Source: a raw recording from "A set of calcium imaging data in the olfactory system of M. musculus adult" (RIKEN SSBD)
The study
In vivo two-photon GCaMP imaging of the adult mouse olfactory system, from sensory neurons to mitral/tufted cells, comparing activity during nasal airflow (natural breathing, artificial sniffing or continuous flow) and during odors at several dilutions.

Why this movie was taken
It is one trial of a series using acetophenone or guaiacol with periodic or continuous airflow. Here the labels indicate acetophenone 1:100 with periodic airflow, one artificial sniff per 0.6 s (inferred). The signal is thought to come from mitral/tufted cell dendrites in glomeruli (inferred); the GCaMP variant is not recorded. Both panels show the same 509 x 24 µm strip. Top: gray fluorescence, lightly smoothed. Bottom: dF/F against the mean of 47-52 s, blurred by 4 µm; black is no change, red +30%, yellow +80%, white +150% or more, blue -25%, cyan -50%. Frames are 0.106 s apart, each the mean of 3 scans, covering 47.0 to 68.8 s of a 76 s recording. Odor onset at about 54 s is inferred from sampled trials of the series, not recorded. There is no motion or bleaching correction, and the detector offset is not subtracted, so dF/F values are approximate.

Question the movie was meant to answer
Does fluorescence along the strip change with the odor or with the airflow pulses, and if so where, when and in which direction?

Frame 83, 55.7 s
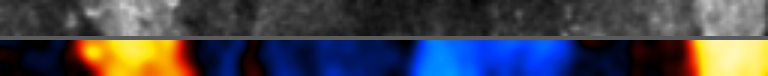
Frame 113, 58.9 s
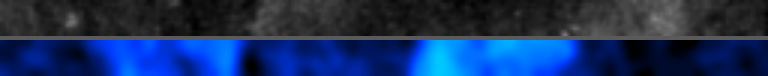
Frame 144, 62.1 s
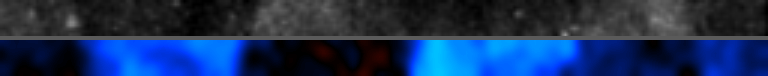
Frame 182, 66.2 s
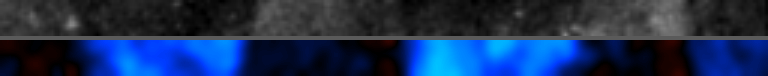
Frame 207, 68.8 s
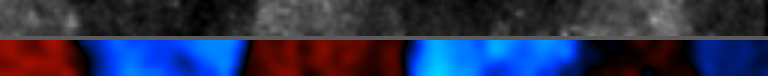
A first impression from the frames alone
Odor-excited glomeruli lose their airflow response and do not regain it, even after the odor's rhythmic effect has apparently ended. Seen: every glomerulus excited at 54.6 s, including the first territory with its brief response, ends below its pre-odor mean without a clear air pulse up to 68.8 s. Unexcited neighbours keep pulsing across sharp borders. Phases in the neighbours return near 60.5 s, so the silence outlasts the probable odor offset by about 8 s. Known from other work: odor and mechanical stimuli share the cAMP cascade in sensory neurons, so adaptation or depolarization block in one receptor class could abolish both. Inference: the memory is specific to each glomerulus and could be sensory, presynaptic or intraglomerular. Odorant retained in the mucus near high-affinity receptors is another possibility the notes did not weigh.

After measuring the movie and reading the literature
Strong odor silences glomeruli's airflow response for seconds afterwards
In one imaged strip of a mouse's olfactory bulb, the patches excited by about six seconds of strong odor almost stopped responding to puffs of air for at least eight more seconds, while neighbouring patches kept responding; with a different, more dilute odor most of them recovered.

The mechanism is untested, and everything comes from one field. What is seen is strong. Before odor, this strip of olfactory bulb follows the artificial sniff at 1.67 Hz. Acetophenone 1:100 excites five territories; in the second the excitation exceeds the pre-odor maximum for only one or two frames. They then sink below the troughs of their own air pulses. At 61.2-68.8 s, 10 of 10 territory-trials (two trials) keep at most 11% of their pulse amplitude; eight are within noise and two keep a small residue. Neighbours keep 80-205% in 8 of 8 traces, so air is still arriving. Drift, clipping, bleaching and frame averaging do not account for this.

The continuous-air movies supply the missing odor timing. They have no air pulses, yet a sniff-rate rhythm appears with odor and stops at about 60.6 s. The reader's 8 s of silence after odor is right as a lower limit, since the file ends at 68.8 s. The fall in tonic signal recurs in both of these movies.

Guaiacol 1:1000 narrows the claim. There, 8 of 10 territory-trials keep 64-115% of their pulses. The second territory is driven about thirty times more in integrated calcium than by acetophenone, yet recovers in about one cycle. Only the left part of the first territory is reduced, to 22-23%, and it is climbing by the end. Across 20 territory-trials, larger excitation goes with better recovery (Spearman 0.50), although the points are not independent and some peaks are display-saturated. So 'odor-excited glomeruli lose their airflow response' holds for this odor and dose, not for excitation in general. Odor and dilution change together, so I cannot say which matters.

The best account, at about 65%, is peripheral: high-affinity receptor neurons adapt or enter depolarisation block, perhaps helped by lingering odorant, so spontaneous and airflow-driven input fail together. Long inhibition inside the glomerulus keeps about 25%, because strong sensory input could recruit it while holding mitral/tufted calcium down. Neither sensory axons nor inhibition was measured.

The nearest paper I opened found peripheral habituation of glomerular odor responses for minutes after 30 s of odor (PMC4585128); a review describes receptor neurons that fire a few spikes and fall silent at saturating doses (PMC8369031). What is left as new is the loss of the airflow response, immediate and nearly complete, beside intact neighbours. Lecoq 2009 could not be opened, nor could the probable source paper, whose Figure 8/S8 may plot these trials. I score it a new case of a known kind. The decisive test is imaging sensory axons and mitral/tufted dendrites together across acetophenone dilutions, with nerve stimulation during the silence.

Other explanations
1. Long intraglomerular or presynaptic inhibition or depression. For: confined to glomeruli, tonic fall. Against: absent in T2 after far larger guaiacol excitation; but strong sensory input could recruit inhibition that keeps mitral/tufted calcium small, which would also yield the positive excess-recovery correlation. Not excluded; about 25%.
2. Lingering acetophenone alone, a subset of the main account. For: neighbours recover over about 4 s. Against: odor rhythm stops sharply at 60.6 s. About half of the peripheral share.
3. Lateral or receptor-level inhibition. Neighbours are mildly suppressed during odor but recover and overshoot, while excited territories do not. About 5%.
4. Air pump stopped. Excluded: 8 of 8 neighbour traces keep pulsing.
5. Bleaching, drift, focus, offset, clipping, averaging. Under 3%: absolute amplitudes, repeated floors, stable structure, and 28 begins with T2a pulses of 32 units.
6. Indicator saturation or slow decay. About 1%: the signal sits at a floor, not a plateau.

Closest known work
NEAREST OPENED: PMC4585128: 30 s odor in GCaMP2 mice reduces later glomerular odor responses (70% at 1 min, recovered by 6 min) while nerve-evoked responses are intact, hence peripheral. Same: glomerular loss after odor. Left as new: loss of the airflow response rather than odor response, near-complete and immediate after about 6 s, with intact neighbours and same-field contrast with another odor.
PMC8369031 (opened, review): sensory neurons at saturating concentrations fire a few spikes and go silent; sensitive glomeruli predicted to be extremely transient; a paired-pulse response recovers in 4 s; calcium imaging usually found less adaptation. Same predicted dynamics; no airflow test in passages read.
PMC6666444 (Lecoq 2009, 'Peripheral adaptation codes for high odor concentration in glomeruli'): tried, not in the open collection; probably the closest precedent, known only by title and citations.
PMC13116878 (opened): basal glomerular activity depends on sensory firing and airflow; no post-odor silence in passages read.
PMC6597857 (opened): artificial inhalation, clean-air responses rare; no long silence in passages read.
PMC3578271 (opened): OFF and inhibited juxtaglomerular cells; different.
PMC7335155 (opened): receptor antagonism; different.
PMC3027679 (opened): no match for terms searched.

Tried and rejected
Rejected: bleaching, drift, clipping and loss of airflow. Rejected: universality; 8 of 10 guaiacol territory-trials keep their pulses. Rejected: silence growing with mitral/tufted excitation (Spearman has the opposite sign). Weakened: 'complete' silence; small residues in 2 of 10 over the whole window and 2 of 10 at the end. Not supported: permanent loss; 28 starts with full T2 pulses, though its T1a and T4 pulses are smaller than in 27 (4.4 against 8.0; 2.9 against 4.0), so recovery of these may be incomplete, or the pulses vary by trial (recording order inferred from file numbers). Cannot be run: 68.8-76 s, a dose series of one odor, sensory axons, no-odor trials, other animals. All ten searches were used.

